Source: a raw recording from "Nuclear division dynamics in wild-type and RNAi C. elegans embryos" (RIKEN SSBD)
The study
A collection of 3D time-lapse DIC recordings of early C. elegans embryos, either wild type (N2) or with one gene silenced by RNAi, made to measure nuclear division dynamics.

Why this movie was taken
It is one of at least three recordings in the collection after RNAi of taf-9 (T12D8.7); wild-type embryos were filmed in the same way for comparison. It was not picked for what it shows and may be uneventful. Imaging is label-free DIC, so there is no fluorescent marker and grey levels reflect optical relief. The six panels are six focal planes of the same embryo, 3.5 µm apart, in reading order (three above, three below); a nucleus can pass from one panel to the next. There are 180 frames, 40 s apart, from 0 to 119.3 min; time since fertilisation is not recorded. Scale 0.158 µm per pixel. Anterior is not marked. Each frame was shrunk and divided by its median brightness, so overall brightness changes over time cannot be judged. 31 frames are missing from this copy and appear black; events there cannot be seen.

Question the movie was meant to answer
When, where and in what order do nuclei divide in an early embryo after taf-9 RNAi, and does this differ from wild type?

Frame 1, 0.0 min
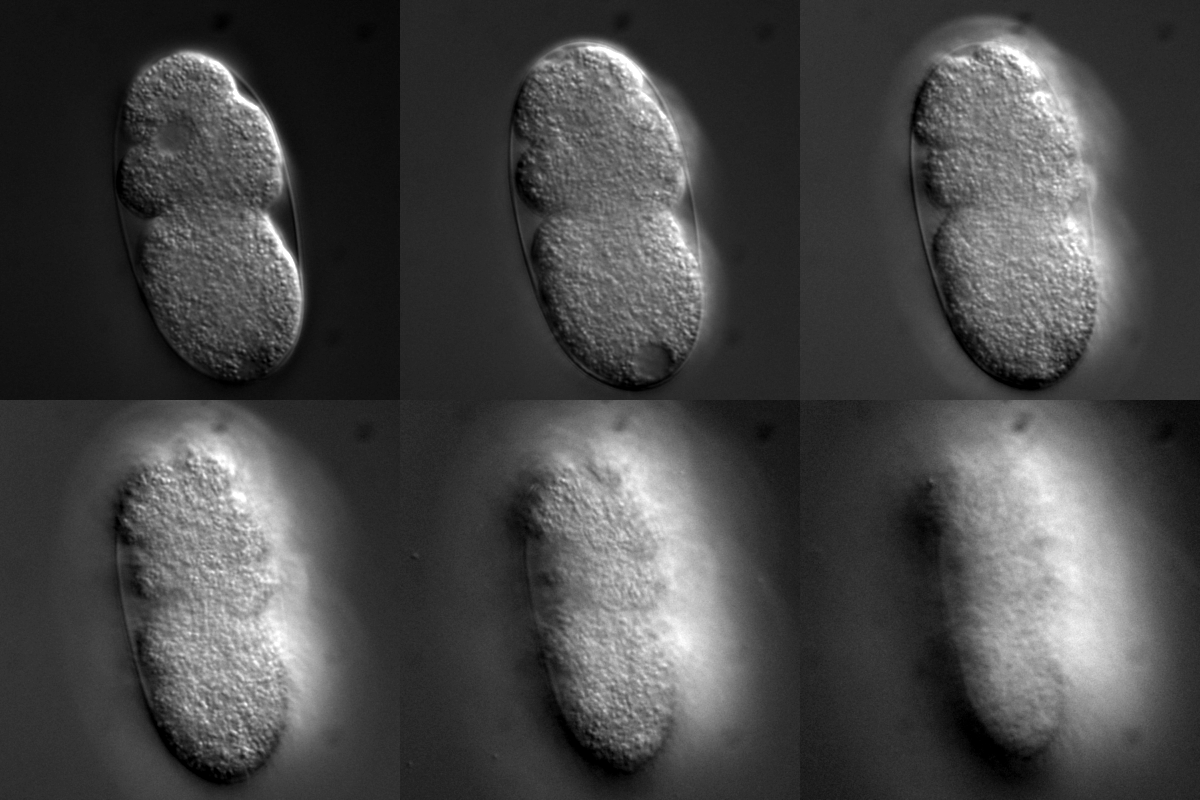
This is a one-cell *C. elegans* embryo inside its eggshell, shortly before the egg and sperm pronuclei meet. Normally, the sperm's centrosomes trigger polarization: the actomyosin cortex contracts and flows toward the future anterior, PAR proteins separate into two domains, and the pronuclei join before the first, unequal division into AB and P1. Each lineage then divides on its own schedule.

TAF-9 is a subunit of the TFIID transcription machinery. The first divisions run largely on maternal products, so I would expect little effect early, and any delay or disorder, especially in gut precursors, only once zygotic transcription matters.

The zygote now appears to be at the pseudocleavage stage. The cortex is thrown into lobes in one half but smooth in the other, and a deep mid-embryo constriction leaves the cytoplasm continuous, with no membrane crossing it. A smooth, granule-free pronucleus lies against the cortex at the smooth end, probably the sperm's, which would make that end posterior. A second clear area in the ruffled half, in a shallower focal plane, is probably the egg pronucleus on its way to join it. Polarization therefore seems well under way, with no division yet and no visible abnormality.

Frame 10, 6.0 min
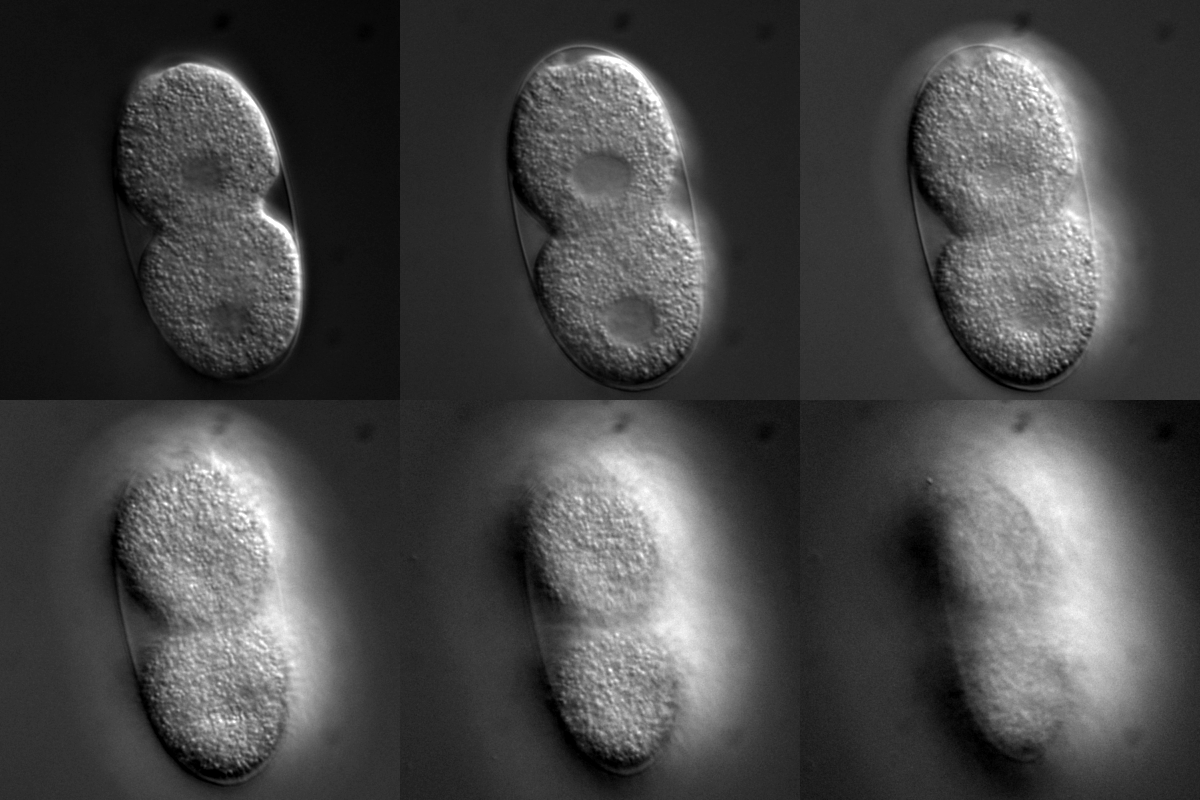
The two pronuclei are now converging, while the zygote remains one cell. The pronucleus at the smooth end stays against the cortex through about 2 min, then leaves it and moves inward. The pronucleus in the formerly ruffled half starts toward it after about 2 min, shifting into the same focal plane. Both have grown, probably through nuclear import as their chromatin decondenses before the first mitosis. In *C. elegans*, the sperm's centrosomes nucleate microtubules along which dynein carries the egg pronucleus, supporting the earlier identities and posterior assignment.

The anterior lobes have smoothed out. The pseudocleavage furrow is sharpest around 4 min, then its neck is broad again by 6 min, with granular cytoplasm still connecting the halves. This regression, with two intact pronuclei and no spindle, argues against cytokinesis. Actomyosin contractility is probably easing as polarization finishes. The sequence looks normal for this stage, with no early effect of taf-9 RNAi apparent.

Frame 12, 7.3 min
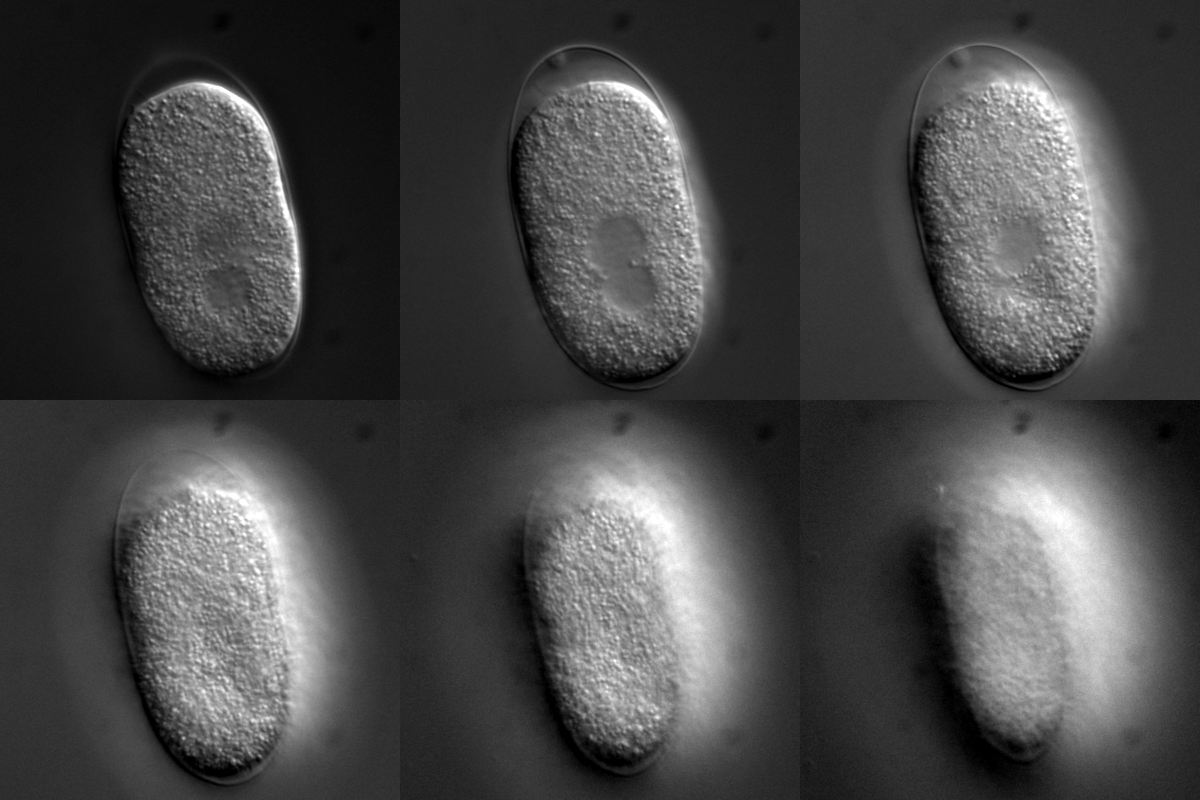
The egg and sperm pronuclei have now met in the posterior half, with the zygote still undivided. The egg pronucleus does most of the travelling: it moves roughly 10 µm through the former neck between 6.0 and 6.7 min, about 0.25 µm/s, then nearly stops. The sperm pronucleus creeps forward by about 4 µm and helps close the last gap, and by 7.3 min they touch, with a notch still marking two separate nuclei. The fast inward run is what dynein pulling along sperm-centrosome microtubules would produce, and a posterior meeting is typical of wild type.

The pseudocleavage furrow relaxes almost completely over the same interval, confirming that it was not cytokinesis. As the flanks refill the eggshell, the anterior end draws back and opens a space there, probably redistributing a constant cell volume. A small body in that space is probably a polar body, which would support the anterior assignment. Next, the joined pronuclei would normally center and rotate before the spindle forms.

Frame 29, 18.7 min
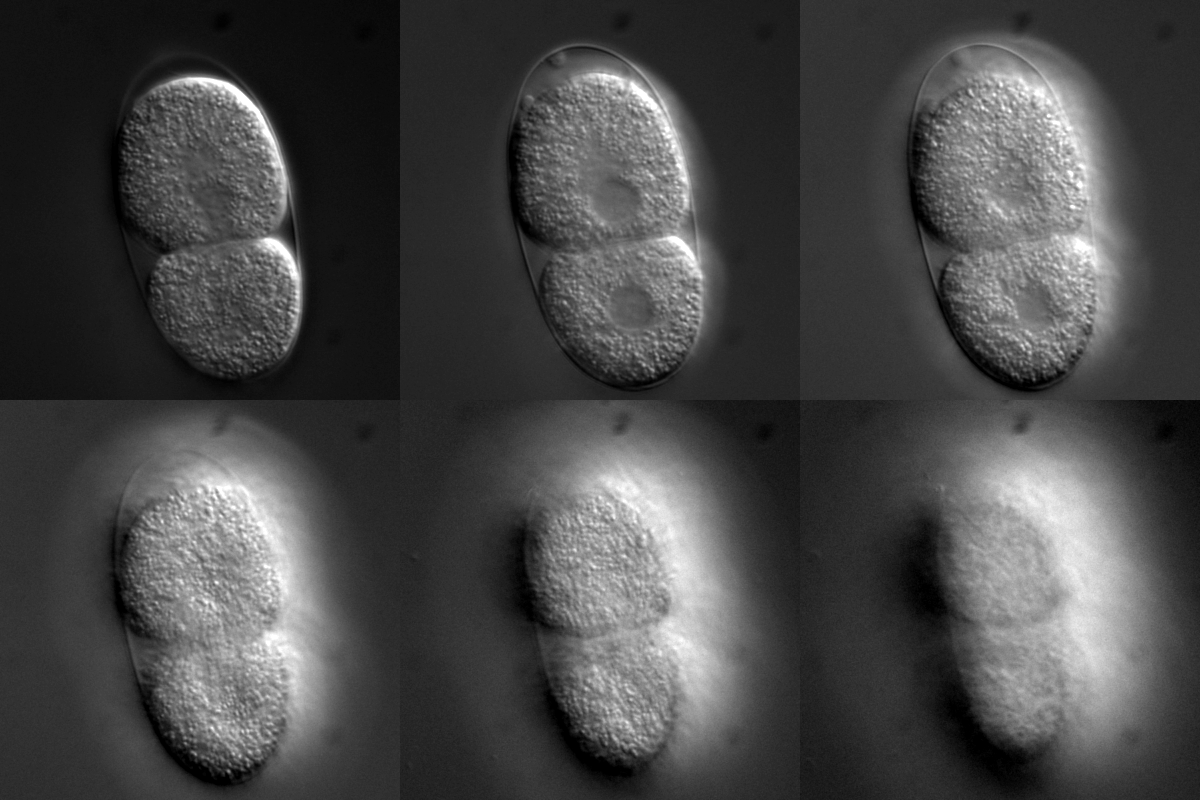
The zygote has completed its first mitosis and divided unequally. By 9.3 min the joined pronuclei have centred and turned, lying one above the other in depth rather than end to end, which would align their centrosomes with the long axis, presumably through dynein pulling on astral microtubules. By 11.3 min their sharp outlines give way to a smaller, hazy clearing, indicating nuclear envelope breakdown. By 13.3 min a granule-poor spindle stretches along the axis toward the posterior, probably in anaphase.

The cytokinetic furrow is cutting in by 14.7 min, deeper on one flank, and unlike the pseudocleavage furrow it persists. By 18.7 min a boundary separates a larger anterior AB from a smaller P1, each with one round, re-formed nucleus. This confirms the anterior assignment and suggests working PAR polarity, which in wild type strengthens posterior pulling. About 7 min from meeting to furrowing looks roughly normal, so taf-9 RNAi shows no evident effect yet.

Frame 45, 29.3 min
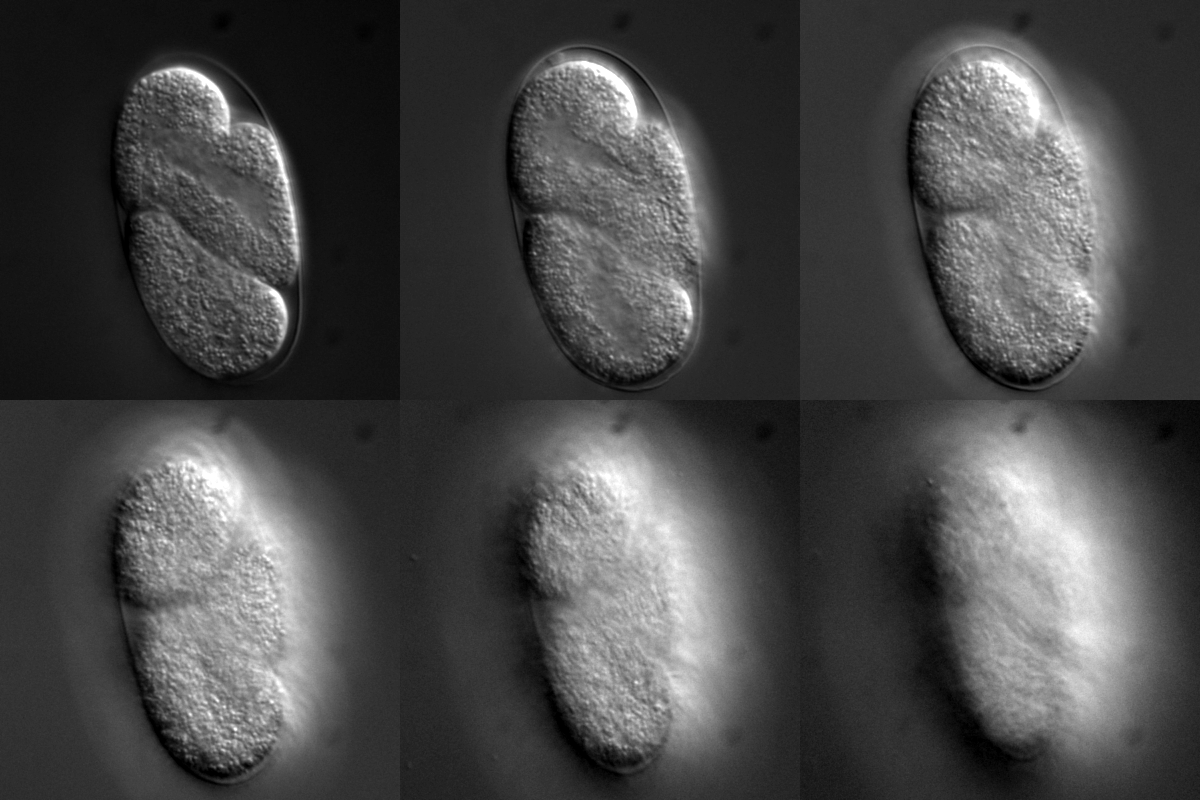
AB and P1 are now in their second round of mitosis, with AB leading. Both nuclei swell and move toward their cell centres by 22.0 min. By 26.0 min AB's nucleus has become an angular, hazy clearing, indicating envelope breakdown, while P1's is still round and sharp. In wild type, PAR-dependent enrichment of mitotic activators such as PLK-1 and CDC-25 in AB, plus checkpoint delay in P1, produce this lead of about 2 min; the same is probably at work here.

By 29.3 min AB has stretched obliquely, with a granule-poor clearing in each half and a furrow cutting in from its anterior flank, though complete separation is not evident. The eggshell probably forces its elongating spindle to tilt: one prospective daughter (ABa) fills the anterior space, while the other (ABp) slides along one flank, skewing P1. ABp's side normally becomes dorsal. P1's clearing has elongated lengthwise, so it has probably entered mitosis. The order looks wild type, as expected of maternally driven cycles.

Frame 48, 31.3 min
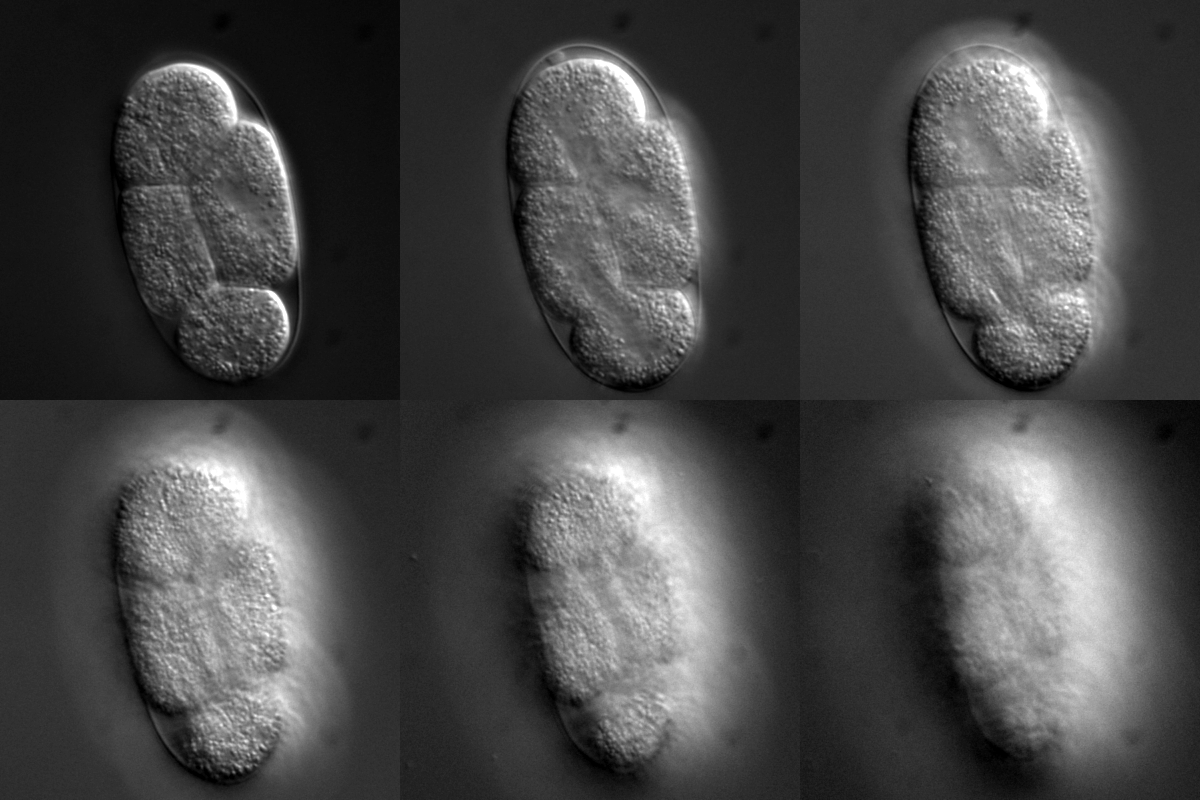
P1 is now dividing unequally, about 2 min behind AB, bringing the embryo close to four cells. P1's clearing lengthens through 30.7 min with no furrow. Then, within one 40 s step, a deep notch cuts in near the posterior end on the flank opposite ABp, setting off a small rounded P2 from the larger EMS. A granule-poor strip still runs through the neck at 31.3 min in one plane, so cytokinesis is probably unfinished. Streaks fanning through EMS are probably granules lined up along spindle microtubules.

The ABa–ABp furrow deepens, while ABa's border with EMS straightens as the cells press together. ABp lies along one flank against both EMS and P2. In wild type, this rhombus lets P2 signal through Notch to ABp and through Wnt to EMS, the latter helping specify gut fate. Order and asymmetry still look wild type; any taf-9 effect would more likely show later.

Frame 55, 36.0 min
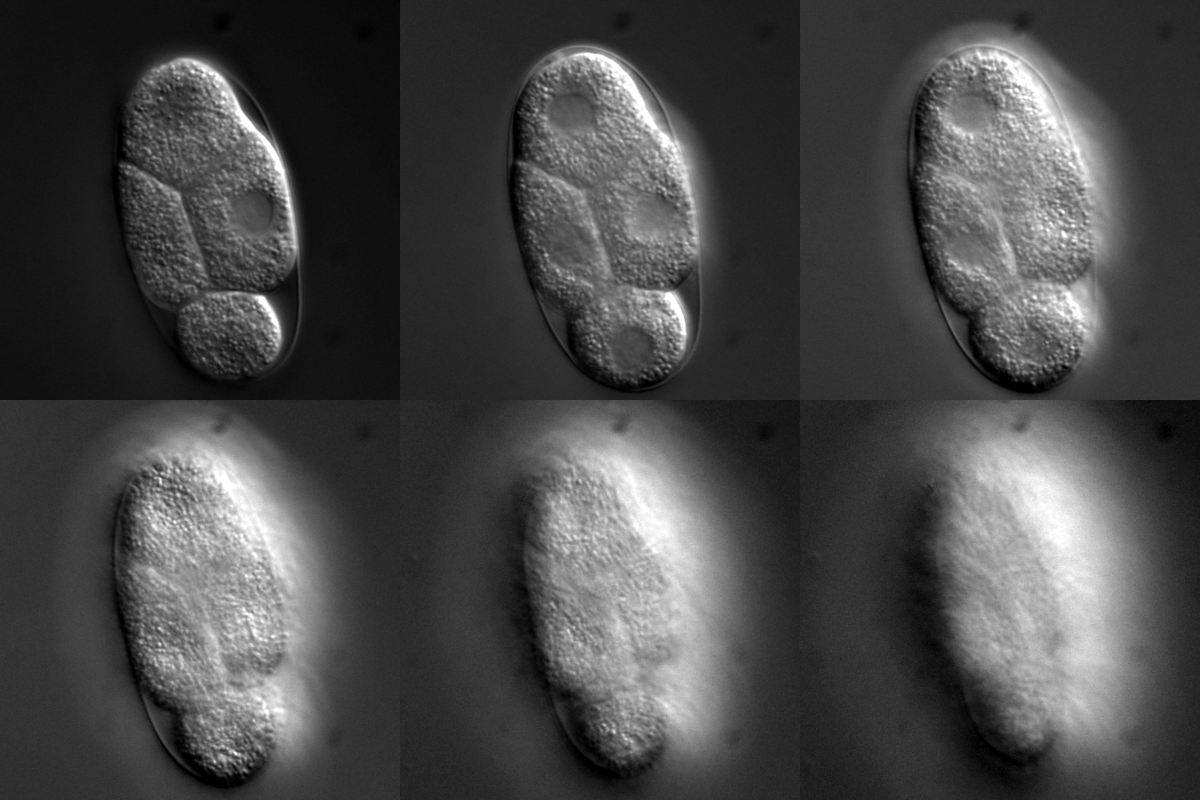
The embryo has completed its second round of division and is now a four-cell embryo in interphase. The granule-poor bridge between EMS and P2 is lost over the first few frames, leaving a continuous boundary around P2, so P1's cytokinesis appears finished. Round clearings sharpen in ABa and ABp and, by about 33–35 min, in P2 and EMS, as nuclear envelopes re-form and the nuclei swell, probably by import. By 36.0 min each cell has one nucleus, with EMS's outline the least crisp, and no extra nuclei are evident, suggesting no gross segregation failure.

The deep cleft between ABa and ABp is largely filled by 34.7 min, while EMS's border with ABa tilts as EMS extends forward along its flank. Relaxing cortical tension after cytokinesis and cadherin-based adhesion probably flatten the cells together within the eggshell. ABp still touches EMS and P2, preserving contacts needed for signalling. taf-9 RNAi still shows no clear defect.

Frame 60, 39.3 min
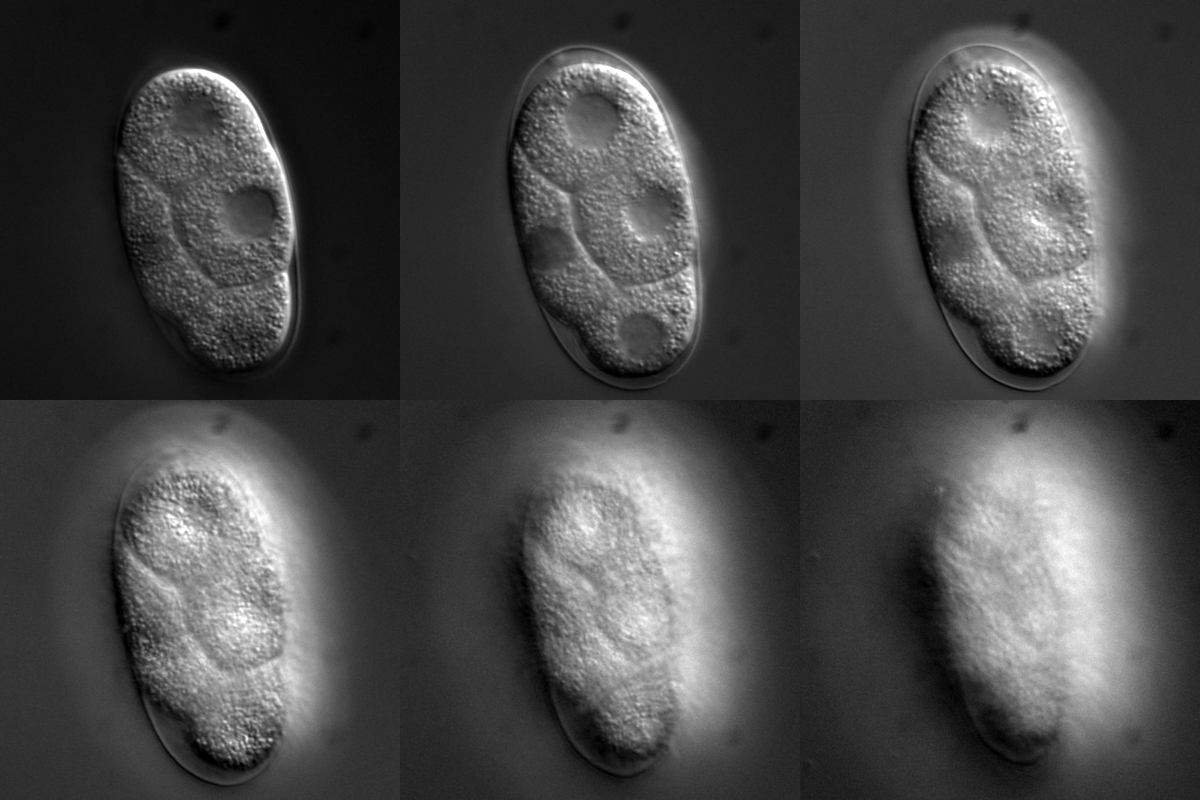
All four cells are still in interphase, or at most early prophase, and their nuclei are growing while the cells press together. ABa, ABp and P2 keep round, sharply bounded nuclei, and the ABa and ABp nuclei look larger, consistent with continued import ahead of division. EMS's nucleus, the least crisp before, is distinct by 38.0 min and lies near its outer, prospective ventral cortex. No envelope has visibly broken down.

The main change is in cell contacts. P2 loses its rounded shape and broadens against ABp, closing most of the cleft between them by 39.3 min, while ABp's straight border with EMS bows into EMS. Adhesion probably spreads the contacts as post-division cortical tension eases, and ABp may be the stiffer or more pressurized neighbour. ABa simultaneously draws back from the anterior eggshell, suggesting tighter packing. EMS and P2 now meet without a crisp border, probably because their contact is oblique to the focal plane, so this alone does not suggest failed cytokinesis. The broad ABp–P2 contact keeps Notch signalling possible.

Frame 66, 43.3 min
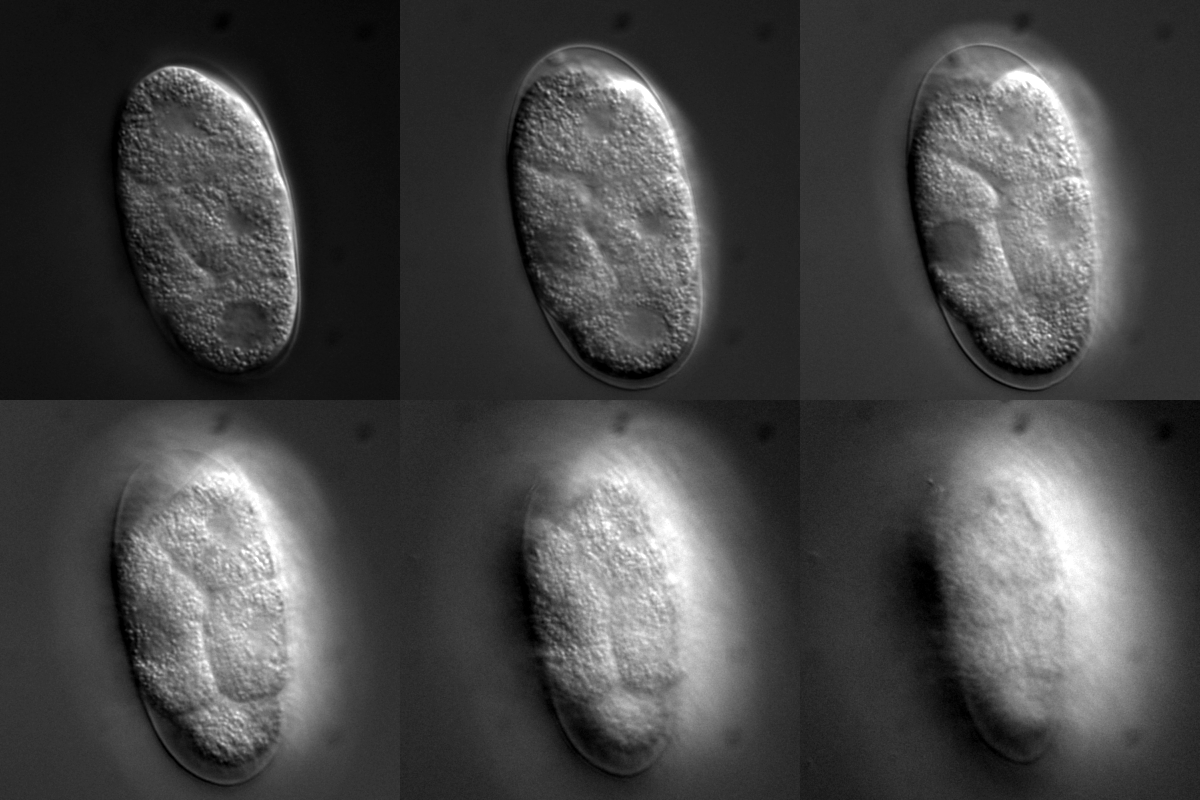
ABa and ABp have entered mitosis nearly together, while EMS and P2 remain in interphase or prophase. From about 40 to 42 min the sharp AB nuclei shrink into hazy clearings, indicating envelope breakdown, about 14 min after AB's. By 43.3 min ABa has one clearing in shallow planes toward the EMS side and another deeper, toward the dorsal flank. Its spindle has therefore probably elongated obliquely in depth, near the left–right axis, though no completed furrow is evident. ABp's spindle is less clear.

The cells shift abruptly between 42.7 and 43.3 min. P2's intact nucleus appears shallower, EMS's deeper, and EMS bulges toward the ABa–ABp junction as deeper ABa leaves the shell. Elongating spindles are probably forcing the embryo to roll within its confining shell, as happens in compressed wild-type embryos; chiral cortical flows may contribute. AB-first order still looks normal after taf-9 RNAi; the delay before EMS and P2 divide is the next informative measure.

